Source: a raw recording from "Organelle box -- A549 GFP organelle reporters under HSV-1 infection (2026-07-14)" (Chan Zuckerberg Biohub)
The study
Live A549 human lung adenocarcinoma cells, each well carrying one GFP-tagged organelle marker, are left uninfected or given mCherry-tagged herpes simplex virus 1 (HSV-1) at MOI 3 and imaged on a spinning-disk confocal every 3 h.

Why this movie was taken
It is one of 32 infected fields (wells C2, D2) with this marker; 18 uninfected fields (A2, B2) are the controls. It was not chosen for what it shows. Well C2, virus added. Top left: GFP labelled EDC4 (P-bodies), but the name is doubtful: the pattern matches ATG101 (autophagosome formation sites) on other plates, so lines may have been swapped. Top right: label-free phase, one plane. Bottom left: viral mCherry, which fills infected cells, one plane. Bottom right: Hoechst (DNA), one plane. Seven frames, 0 to 18 h after virus addition; 0.351 µm per pixel. GFP is a maximum projection that may not span the whole cell depth; the other panels can miss material out of plane. Fluorescence has gamma 0.7, fixed contrast and possible saturation; bleaching, drift and focus are uncorrected. Cells can move, divide or detach unseen between frames.

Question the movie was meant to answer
Do the GFP pattern, cell shape, viral mCherry and DNA stain change over 18 h after virus addition, and in which cells?

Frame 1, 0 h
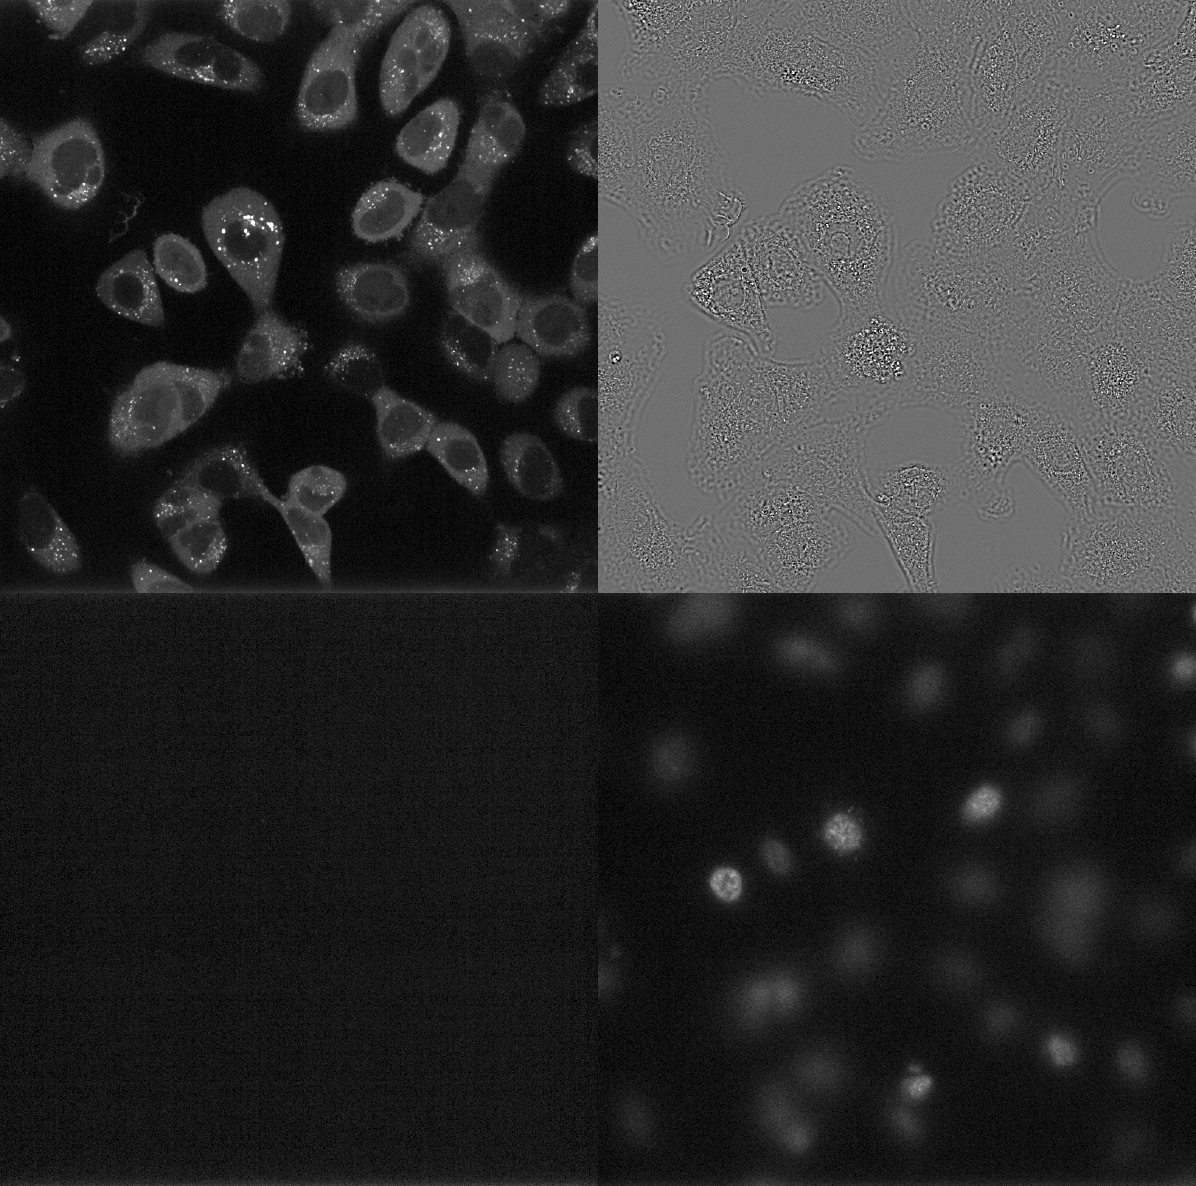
These A549 lung epithelial cells have just met HSV-1 and still behave as an uninfected population: most are flat, attached and in contact with neighbours, and none shows mCherry above background, as expected before viral genes are expressed. The tagged protein is spread through the cytoplasm, dimmer in most nuclei, and concentrated in small puncta, often clustered on one side of the nucleus. If it is EDC4, these are P-bodies, condensates of mRNA decapping and decay factors; if ATG101, they are sites where the ULK1 complex starts autophagosomes. Puncta alone cannot decide this. Cells already differ: one teardrop-shaped cell has unusually large, bright puncta around its nucleus, too early to blame on viral gene expression.

From other work, HSV-1 capsids travel along microtubules to the nuclear pores and release their DNA; replication compartments then push host chromatin aside. The virus can touch either candidate pathway, since its vhs protein degrades mRNA and ICP34.5 restrains autophagy through Beclin 1. At MOI 3, about 95% of cells should receive infectious virus if it distributes randomly. The experiment asks whether puncta, shape and chromatin then change alongside mCherry. Hoechst resolves chromatin texture in only a few nuclei; the others are mostly out of focus, so their dimness says little about DNA.

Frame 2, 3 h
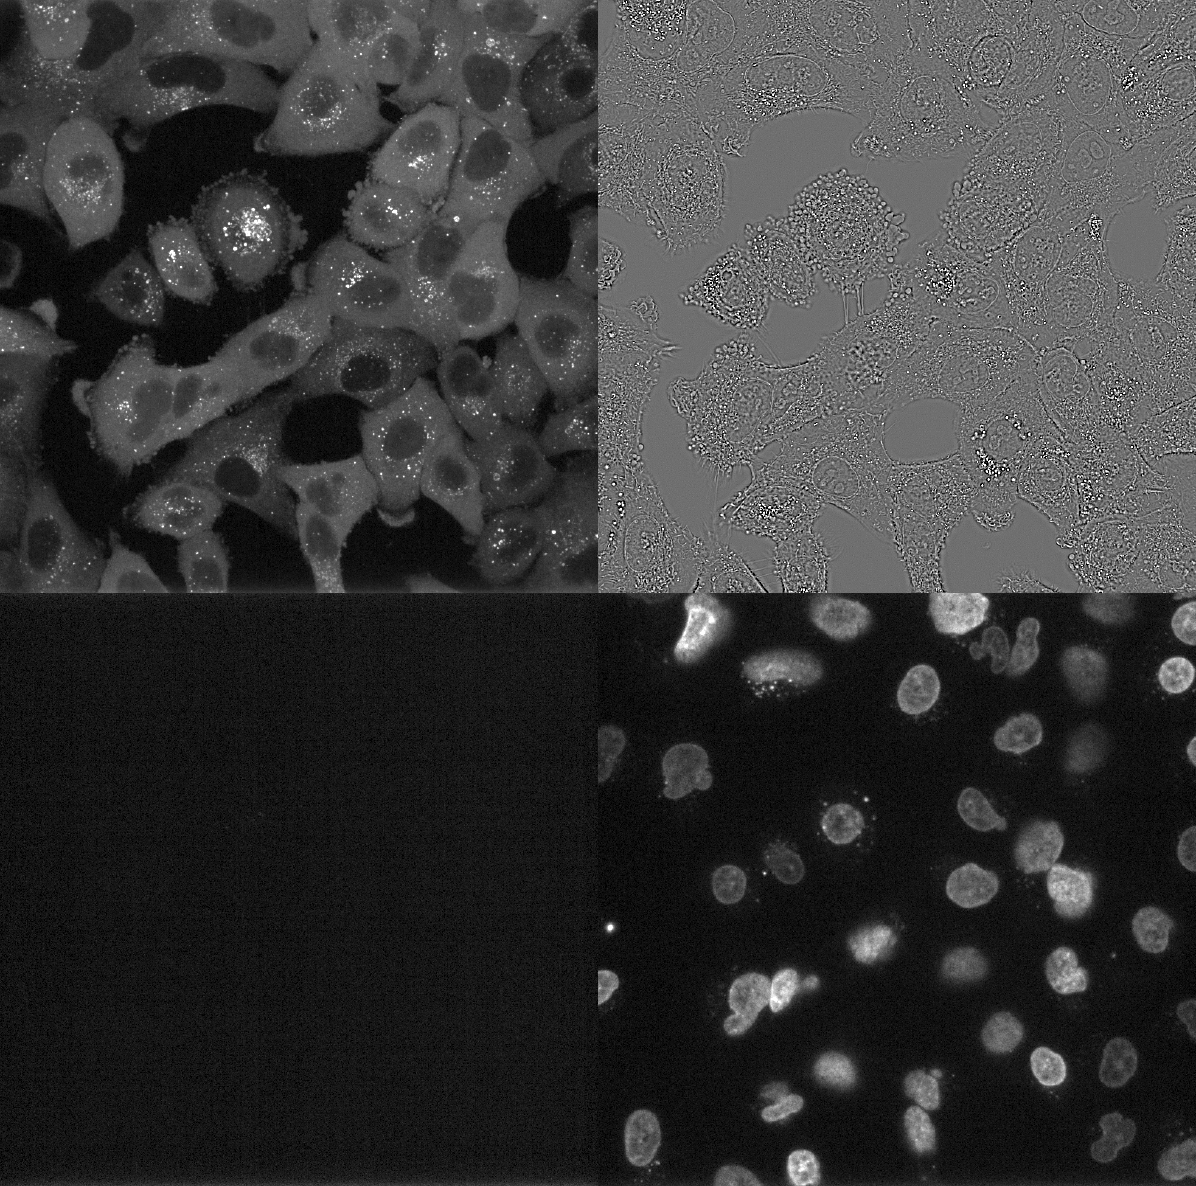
Several cells are pulling in their edges before any makes detectable mCherry. The teardrop-shaped cell has lost its tail and rounded up, leaving thin, probable retraction fibres toward its neighbour; it and several nearby cells have knobbly, bleb-like margins in phase, while most others stay spread. Blebbing suggests cortical actomyosin contraction, perhaps provoked by viral entry or early genes, but it is not specific: the cell at the foot of the tail was already knobbly at 0 h, and uninfected fields contain occasional cells with such margins. Without mCherry, infected cells cannot be identified; reporter protein may simply lag entry.

The former teardrop cell now packs more bright puncta over its nucleus, and some neighbours also have coarser clusters. A few puncta look ring-like, which would fit membranes better than P-bodies, but this is near the resolution limit.

The broad cytoplasmic GFP gain and sharper nuclei probably reflect a focus shift, since phase already showed spread cells at 0 h. Lobed nuclei are now resolved, but not clear chromatin displacement.

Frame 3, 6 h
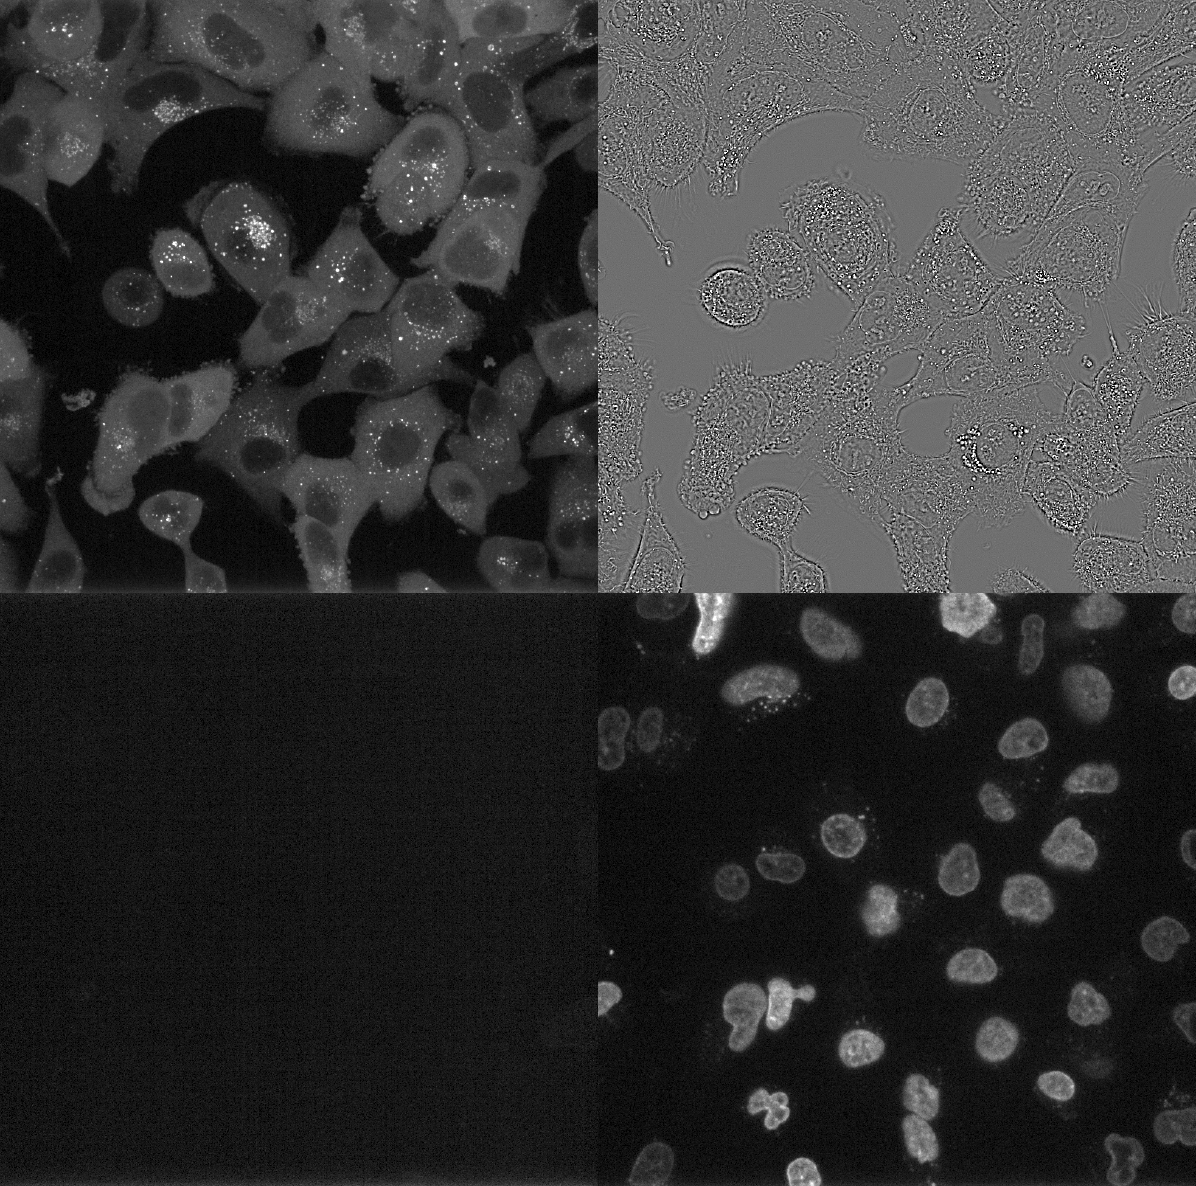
Viral gene expression is just becoming detectable: two cells at the right edge of the field now hold a faint trace of mCherry, absent at 3 h. Their nuclei, partly outside the field, have a brighter rim and a darker patch, which could be the start of chromatin displacement; most other nuclei in focus stay evenly stained.

The contraction seen at 3 h has partly relaxed, but cells are losing contact with neighbours and bare gaps are opening. The former teardrop cell blebs less and has stretched to meet a cell below it, so some of its early response was reversible. One small cell beside it has gone the other way, becoming a smooth, dim sphere. Its nucleus is not condensed, so detachment or cytoskeletal collapse fits better than late apoptosis. The long multinucleate group has pulled away from a neighbour, and fine, probable retraction fibres line several edges. These reshaping cells have no detectable mCherry, so their changes cannot yet be assigned to infection.

Large puncta persist in the former teardrop cell. Two blebbing cells now share one oval outline around two nuclei, with a border still visible between them, so they are abutting or overlapping, with fusion possible.

Cytoplasmic Hoechst dots, already present at 3 h, may be dye in lysosomes or mitochondrial DNA.

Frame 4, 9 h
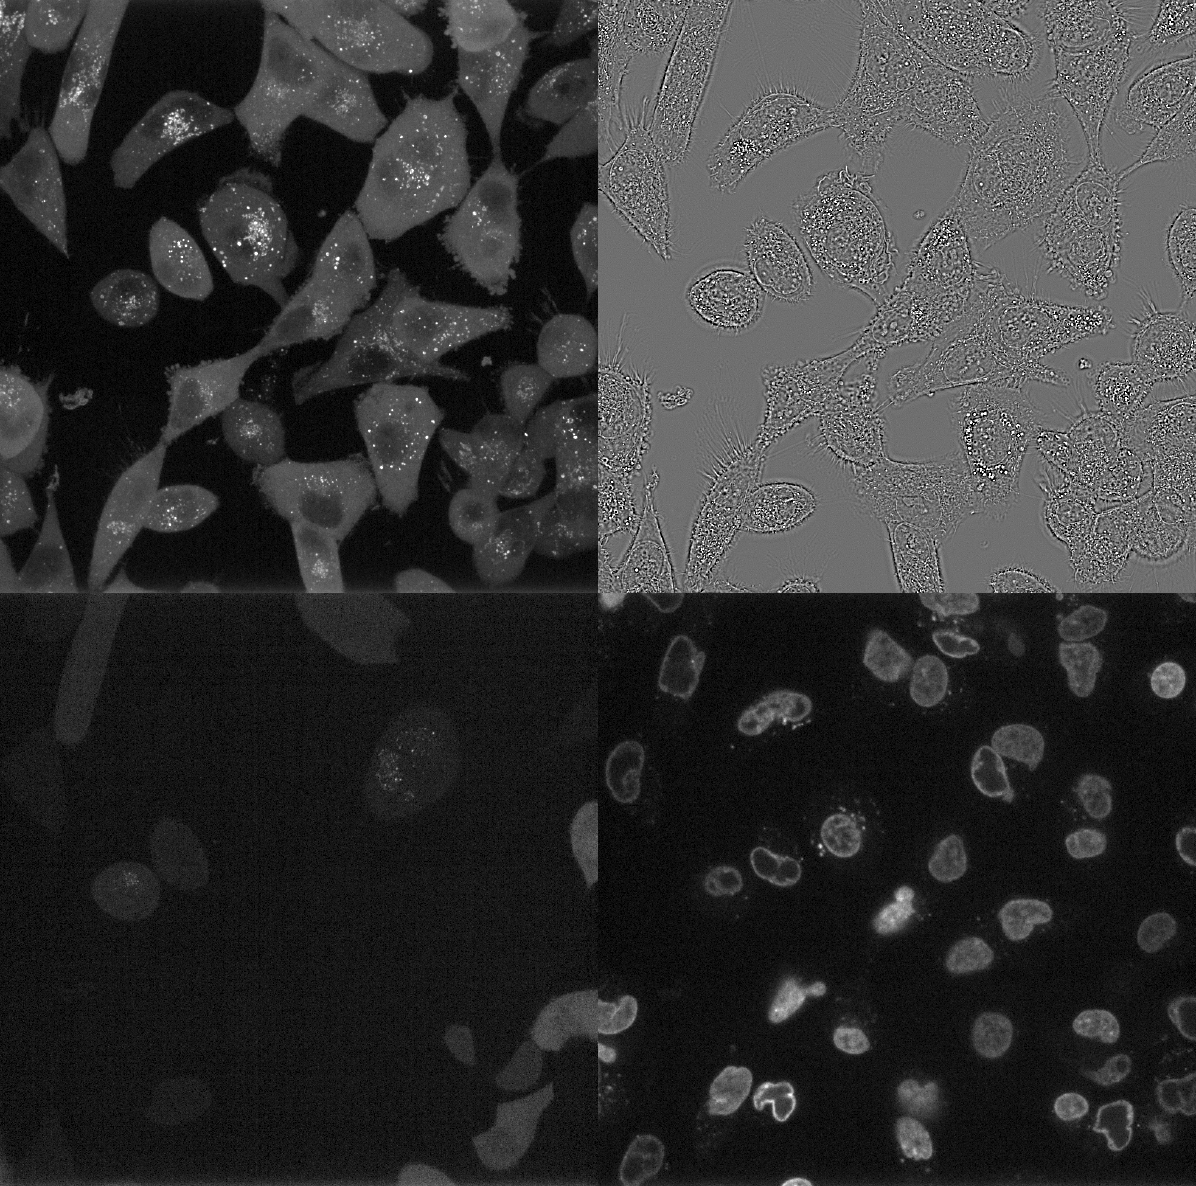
Infection is now visible cell by cell: about a dozen cells contain mCherry, dim in most and strongest at the right edge, where its first trace appeared, and in the lower-right cluster. In many of them chromatin has thinned to a rim around a dark nuclear interior, which fits expanding viral replication compartments (as in PMC6832731); most nuclei of mCherry-negative cells stay evenly stained. The former teardrop cell and a mottled-nucleus cell above it show dark nuclear gaps without clear mCherry, so chromatin change may precede detectable reporter.

The small sphere now has mCherry and a hollowed nucleus, so its rounding at 6 h was probably infection-related. In the oval pair, one nucleus is emptied and the other even, yet the border between the cells has gone and mCherry fills a single outline. That favours fusion, with nuclei out of step, although overlap is not excluded.

The pair's bright mCherry dots lie inside its two nuclei, most of them in the emptied one, and the sphere has weaker dots in its chromatin-poor interior. They could mark viral assemblies or clumped reporter; they do not match GFP puncta, so lysosomes and bleed-through fit poorly.

Bare gaps have widened as cells narrow, including mCherry-negative ones. GFP puncta do not track mCherry: large ones occur with and without it.

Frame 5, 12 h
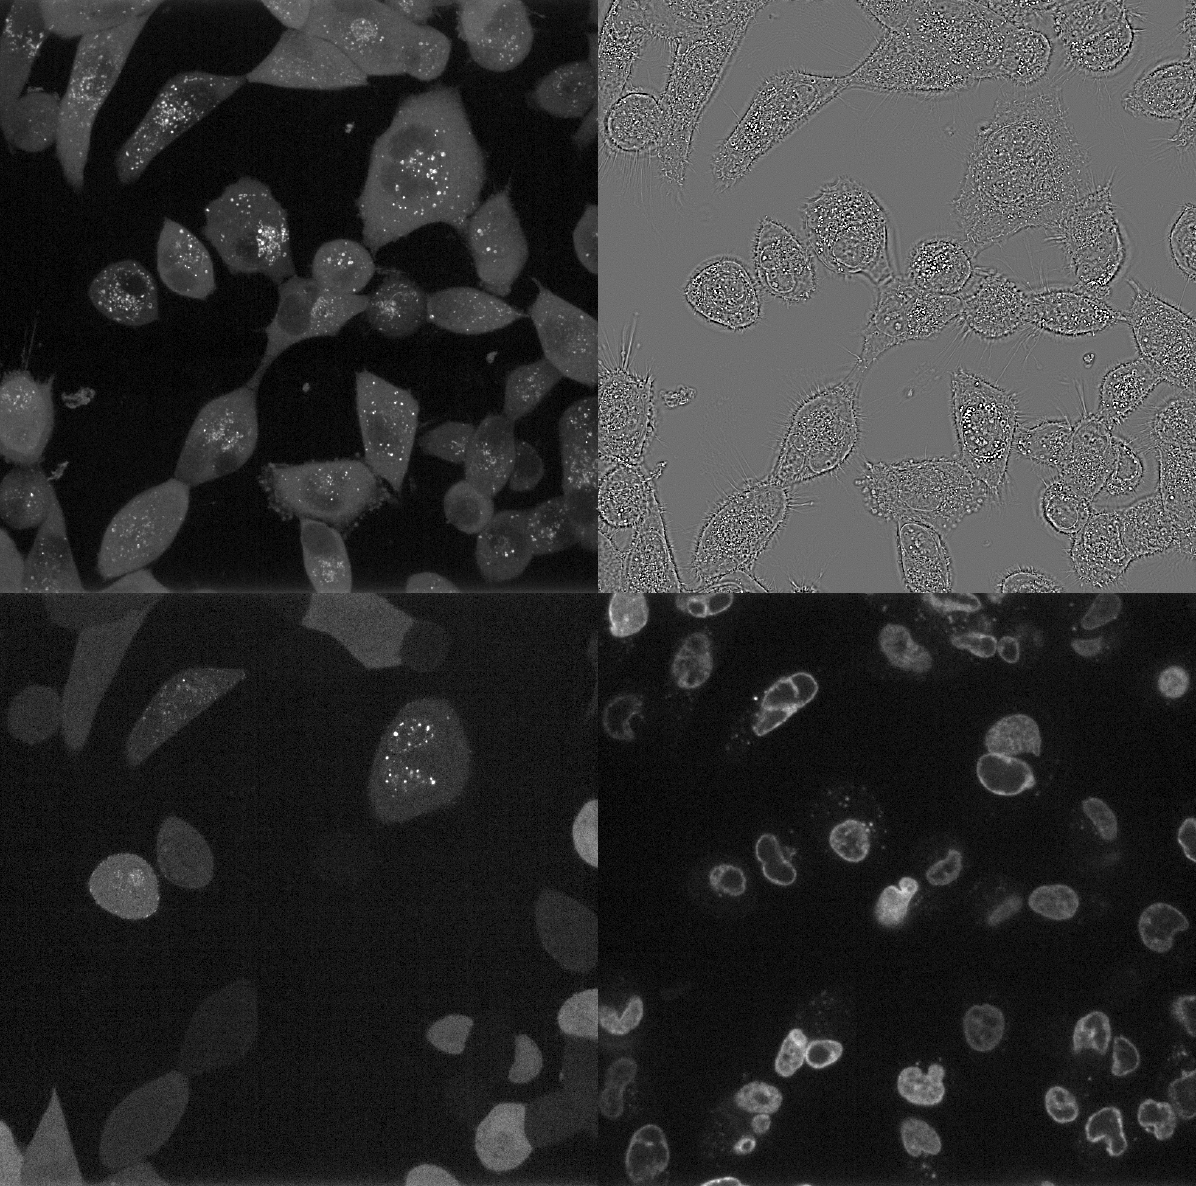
Infection is advancing unevenly: cells already making mCherry have brightened, and more have crossed detection, so about half now contain it. The mottled-nucleus cell now contains mCherry, and its chromatin has opened into rimmed, hollow compartments, supporting the idea that replication compartments can appear before detectable reporter. The former teardrop cell remains negative, with dense puncta beside a still-mottled nucleus. New positives could be slow first-round infections or early spread; in another mCherry-HSV-1 line, onset varied by more than 3 h even at MOI 5 (PMC5671993), and three-hour sampling cannot separate these.

The small sphere is brighter and slightly angular, so it is probably still attached. In the large binucleate cell, mCherry foci have intensified inside both nuclei, the hollow one and the evenly stained one. Both nuclei therefore hold reporter, although only one has displaced its chromatin. The foci avoid the GFP puncta, which lie in the cytoplasm, so bleed-through cannot explain them.

Central cells, mostly mCherry-negative, have retracted into rounded or spindle shapes joined by narrow contacts, and one below them blebs vigorously. Uninfected fields instead close their gaps by this time, so this retraction goes with virus exposure even where reporter is not yet visible. GFP puncta persist in both groups, with no consistent gain or loss.

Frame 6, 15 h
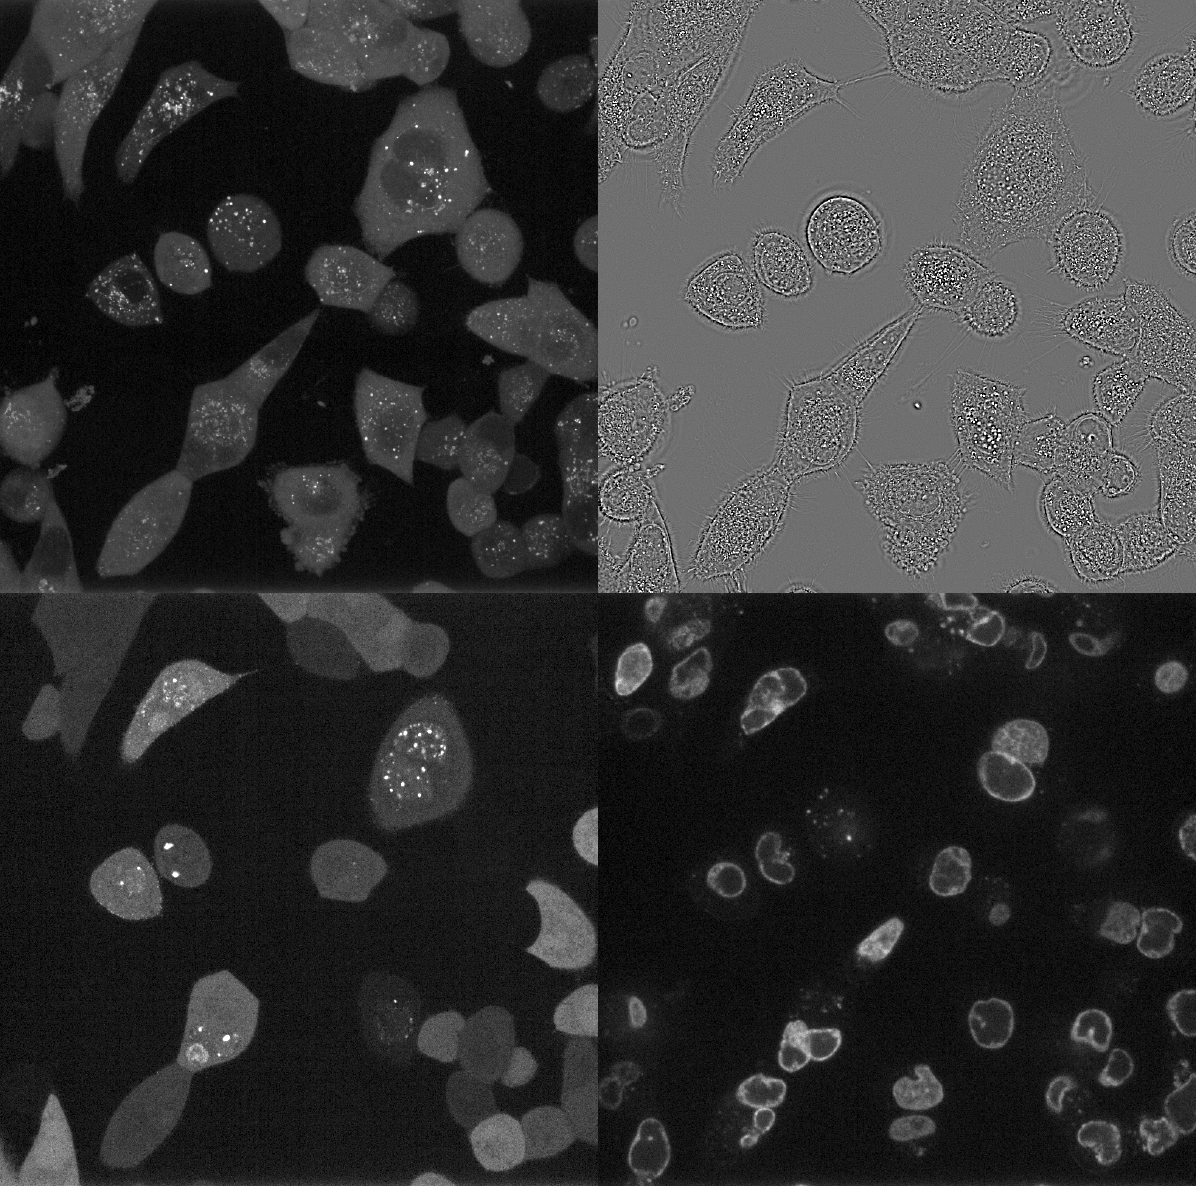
Viral expression is accelerating: about three-quarters of cells now contain mCherry, with steep gains in the mottled-nucleus cell and the upper cell of the lower-left chain. One central round cell has newly become clearly positive. Another cell, between the blebbing cell and the lower-right cluster, has dim mCherry, yet its chromatin has shifted from mottled to a rim around an enlarged, hollow nucleus. That is the best case yet for replication compartments preceding obvious reporter. At the right edge, a bright cell with rimmed chromatin curves around a negative, evenly stained neighbour.

mCherry foci have grown inside both nuclei of the binucleate cell. Two large ones have appeared in the lobed nucleus of a cell where reporter was diffuse, and a ring-shaped focus lies in a hollow nucleus of the upper chain cell. Bright foci are almost all nuclear and rarely meet GFP puncta, so reporter gathering in or on viral nuclear structures, or clumping there, fits better than lysosomal capture; the movie does not identify them.

The former teardrop cell, still without clear mCherry, has become a sphere. Its puncta are dispersed, perhaps partly by geometry, and its nucleus has left the imaging plane. Another cell without clear mCherry also rounded, while the central chain broke, so shape loss still does not require obvious reporter.

